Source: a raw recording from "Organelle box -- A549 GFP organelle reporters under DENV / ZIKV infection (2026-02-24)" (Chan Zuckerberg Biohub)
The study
Live A549 human lung adenocarcinoma cells, each well carrying one GFP-tagged organelle marker, are imaged in 3D every 6 h on a spinning-disk confocal. Conditions are two uninfected replicate wells, dengue virus and Zika virus.

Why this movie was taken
It is one of 9 fields of dengue well C5 in a collection comparing organelle reporters with and without virus; it was not chosen for what it shows. Left: GFP-RAB11A, a marker for recycling endosomes, as a maximum projection that may not span the cells' whole depth (gamma 0.7, fixed contrast, brightest parts can saturate). Right: the same field in label-free phase, one plane. Scale 0.352 µm per pixel. Only 4 frames, at 0, 6, 12 and 18 h after the first; filming began a few hours after virus was added, exact delay and dose not given. No channel reports which cells are infected. Cells can move, divide or detach unseen between frames. Bleaching, drift and focus are uncorrected. Fields of one well may overlap and are not independent replicates.

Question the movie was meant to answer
Do the amount and distribution of the RAB11A signal, and the cells' number and shape, change over 18 h in the dengue well, and does any change differ from uninfected wells?

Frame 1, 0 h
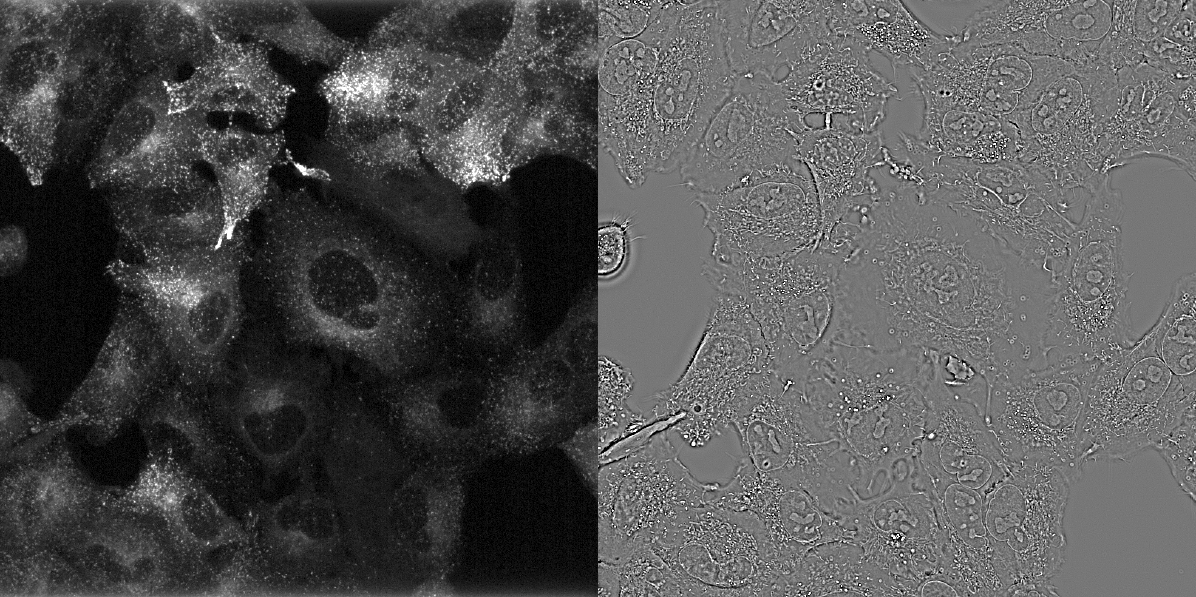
These A549 lung carcinoma cells use RAB11A, a small GTPase, to return endocytosed receptors and membrane to the surface. In its GTP-bound form it recruits effectors that couple vesicles to motors and tethering complexes; the vesicles typically shuttle between a pericentriolar recycling compartment and the cell edge. Dengue enters by endocytosis and replicates on remodelled ER, so the experiment asks whether infection also disturbs this recycling route.

At this point, a few hours after virus addition, the recycling system looks organised. GFP-RAB11A marks scattered puncta throughout the cytoplasm, and many cells gather them in a hazy cluster beside the nucleus, probably around the centrosome. A few cells carry it at pointed corners and tapered ends, and a granular strip beside one cell is as bright. These may be retracting tails, or sites where vesicles are delivered or held; signal there saturates and thin, folded membrane could add to it. Reporter level differs widely between neighbours, more likely from uneven expression than infection, though nothing here identifies infected cells.

Two similarly bright cells face each other across a cleft spanned by a short strand, about 6 µm long and dotted with RAB11A, probably sisters finishing cytokinesis; in other cells RAB11 and its effector FIP3 carry vesicles into the furrow and midbody (PMC3310825). One very large cell has a lobed nucleus, perhaps polyploid. Most cells are spread and attached in a gapped sheet, with roughly a tenth to a fifth of the field bare. A rounded one at its margin could be dividing, loosely attached or dying, so widespread cell damage is not evident.

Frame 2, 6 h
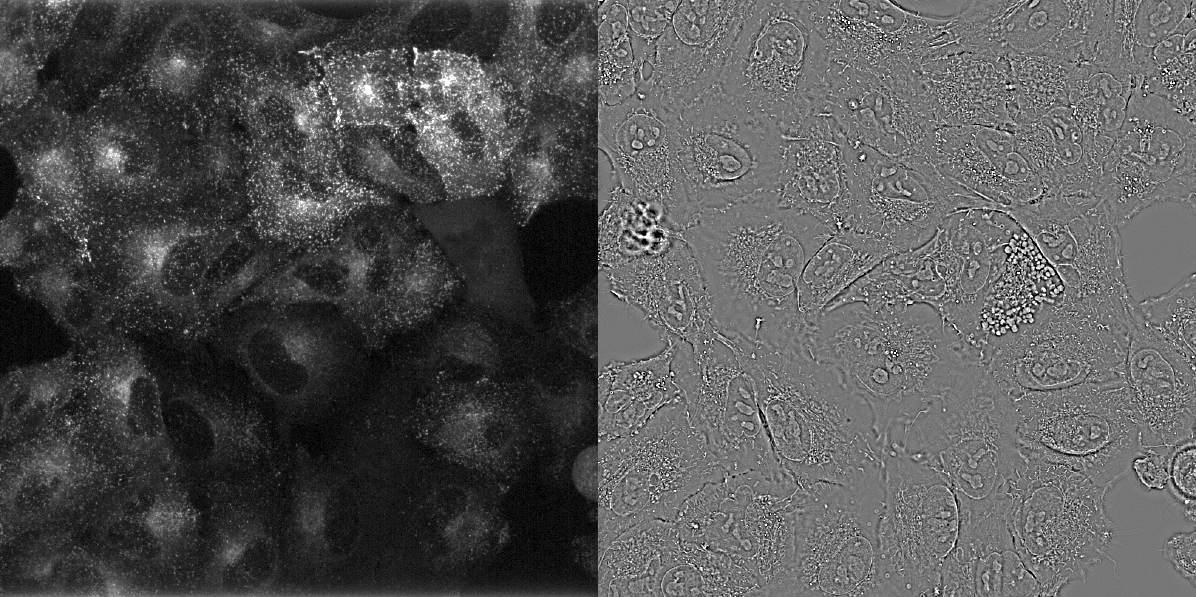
The cells have closed most of the gaps in the sheet, leaving about 3-7% of the field bare, while keeping their recycling system organised. They now spread broadly and meet along shared borders, probably by spreading and migration, with division a possible contributor. RAB11A still marks dispersed puncta, and several cells show a compact juxtanuclear focus, one nestled in the notch of an indented nucleus. This fits vesicles still being gathered around the centrosome, so there is no obvious collapse of the compartment. The brightest tapered ends are largely gone; short RAB11A-rich patches remain at a few cell edges, including where two bright cells meet, perhaps because free edges became contacts. The dotted bridge is no longer recognisable, but six hours is too long to confirm abscission.

A cell with at least two nuclei now carries a large pack of refractile vesicles that was not seen in the field before. RAB11A haze and puncta fill the packed region, brighter than its surroundings, but do not ring individual vesicles. Recycling endosomes therefore lie among or above them, and the vesicles themselves are more likely lysosomes, lipid droplets or other vacuoles. A clump of refractile blobs, with little RAB11A of its own, lies over cells at one margin and is probably a dying or detached cell. The smooth sphere at another margin, with diffuse RAB11A, could equally be rounded for mitosis. Neither can be assigned to dengue without infection labelling.

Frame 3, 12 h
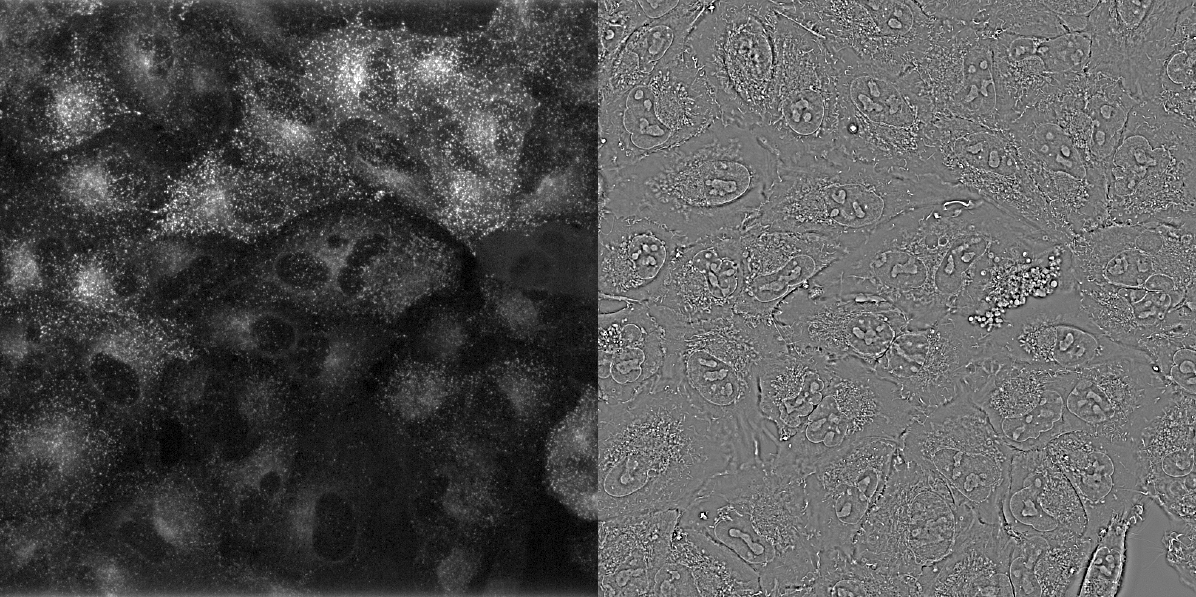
The cells have carried on filling the sheet, leaving under 2% of the field bare, while keeping their recycling compartments near the nucleus. Several nuclei now sit in close pairs and visible nuclei rise from about 40 to nearly 50, which fits recent divisions as well as inward migration, although no mitosis was clearly caught. RAB11A still forms juxtanuclear clusters surrounded by dispersed puncta, some looking broader and grainier than at 6 h, perhaps because vesicles are less tightly gathered; changes in cell shape or focus could do the same. A few nuclei curve around a grainy, organelle-rich zone, probably the same centrosomal region. One cell carries dense puncta toward a pointed edge, and short RAB11A-rich streaks mark a few tips, while the earlier patches between the bright cells have gone, so edge enrichment seems transient.

The multinucleate, vacuole-filled cell has flattened, and its vesicles now cover about half their earlier area, drawn into a narrower strip along its margin; they may have been dispersed, cleared or lost. RAB11A still overlies the strip as haze without outlining vesicles. The clumped, probably dying cell is no longer visible; it may have detached. Widespread dengue damage or collapse of recycling is not evident, but infection status remains unknown.

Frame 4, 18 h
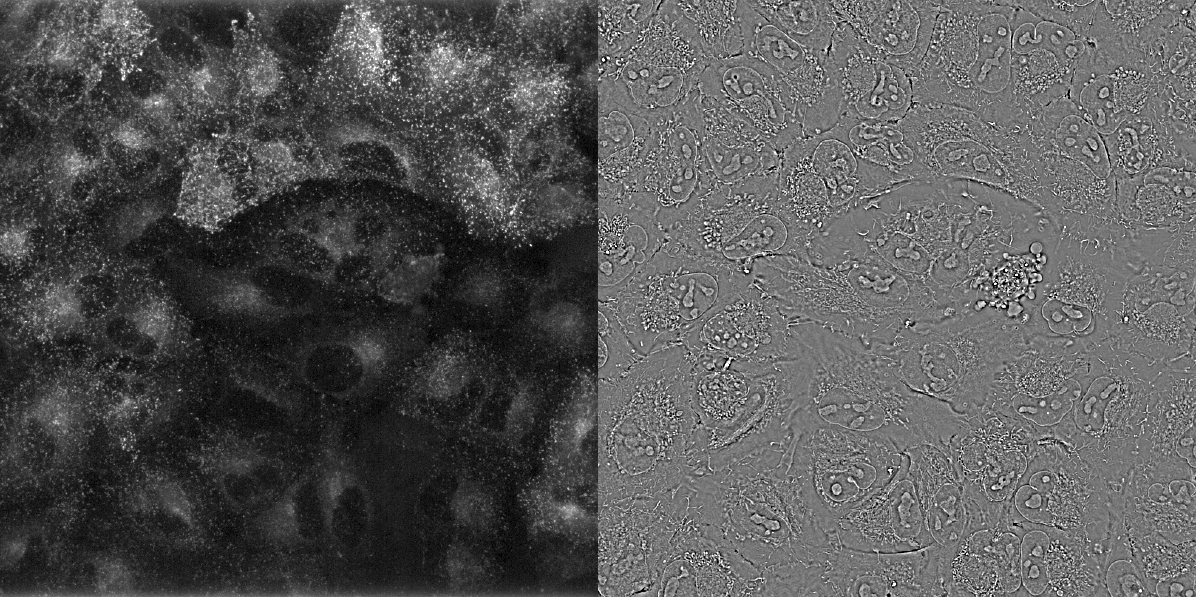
The cells have now essentially completed the sheet, closing the last sizeable gap, and most keep a recycling compartment beside the nucleus. The most widespread change is around that compartment. Many nuclei are now curved or notched around a rounded, finely granular zone roughly 15 µm across, edged by larger granules, and RAB11A often fills it as broad haze and puncta rather than a tight focus. This may be the normal centrosome and Golgi region, made plainer by packing or focus. It could also be ER gathered by infection: in other cells dengue collects ER into a rounded compartment beside the nucleus, but mature ones were reported only at 48 h (PMC8699624). Neither ER nor virus is marked here.

A bright cell, probably the triangular one seen at 12 h, is now a compact polygon with one of these zones, its RAB11A vesicles forming a dense, almost net-like pattern. The very large multinucleate cell beside it has bulged its curved border toward it, so crowding may contribute. Bright RAB11A clusters also mark a few other cell edges, supporting transient edge enrichment.

Two neighbours are joined by a short, thick strand like the bridge at 0 h, probably sisters in late cytokinesis, so division apparently continues. RAB11A puncta lie in the cleft, though the strand is not clearly loaded with them. The large refractile vesicles have drawn into a rounder clump at the large cell's margin, overlapped by RAB11A haze; they could be stored vacuoles or remnants of a dead neighbour. There is no widespread rounding, cell loss or recycling collapse, but attributing anything to dengue requires infection labelling.

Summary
RAB11A is a small GTPase that, when GTP-bound, links recycling vesicles to motors and tethers, helping return endocytosed membrane and receptors to the surface. Over the movie these A549 cells kept that system running while they filled their sheet. At 0 h a tenth to a fifth of the field was bare; RAB11A marked scattered puncta, hazy juxtanuclear clusters and bright tapered ends, and a dotted bridge joined two probable sisters. By 6 h cells met along shared borders, most bright ends had gone and several cells had a compact focus beside the nucleus. At 12 h clusters persisted, some broader and grainier. By 18 h the sheet was essentially complete, many nuclei curved around a rounded granular zone that RAB11A often filled as haze and puncta, and a second bridge suggested continuing division. Spreading, migration and proliferation probably all contributed, although cell movement and field drift could too. A clump and a few rounded cells may reflect limited injury or, for smooth spheres, mitosis. Dengue replicates on remodelled ER, but no effect on recycling can be assigned here.

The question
Partly. Coverage rises from about 80-90% to complete and visible nuclei from about 37 to 50 by eye; cells become more polygonal without widespread rounding or loss. Mean RAB11A signal per covered area rises about 12% and detected puncta per covered area about 19%. Four uninfected fields from two wells fill their gaps in the same way, with signal changing by -11% to +9% and puncta by -4% to +15%, and a second dengue field by about +9% and +11%. With so few fields, and bleaching, focus and thickness uncorrected, these small differences do not show a dengue effect on amount. Bright ends and edge patches come and go in uninfected wells too. The possible difference is distribution around the nucleus: curved nuclei around rounded granular zones look commoner at 18 h in the two dengue fields than in the four uninfected ones. That comparison was by eye, some uninfected images showed nuclei less sharply, and infected cells are unmarked, so it is a lead rather than a result.

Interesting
1. At 18 h many nuclei wrap around a granular zone roughly 15 µm across, often filled by RAB11A haze. In other cells dengue gathers ER into a rounded compartment beside the nucleus, maturing by 48 h (PMC8699624); ordinary centrosome and Golgi crowding, or focus, could look similar. Confidence in the pattern is moderate, in a viral cause low. Test with ER, Golgi, centrosome and viral double-stranded RNA markers, scoring more fields blind at matched density.

2. A very large multinucleate cell carries or adjoins refractile vesicles from 6 to 18 h, their area falling from about 650 to 325 µm². It could reflect failed cytokinesis, fusion or engulfment of a neighbour; the vesicles may be lysosomes, lipid or debris. An uninfected field also has vesicle-filled cells, so these are not evidence of dengue. The association is fairly certain, the origin is not. Test with minute-scale imaging and membrane, lysosome and lipid dyes.

3. A few cells, clearest near the bright cells from 0 to 12 h, show smooth, diffuse signal with few puncta. An uninfected field contains a brighter, similarly smooth cell, so dengue is not needed to explain them. RAB11A there may be mostly cytosolic and inactive, or the signal may be cleaved GFP or autofluorescence. Confidence in the pattern is moderate, in the cause low. Test with RAB11A antibody staining, blotting and untagged cells.

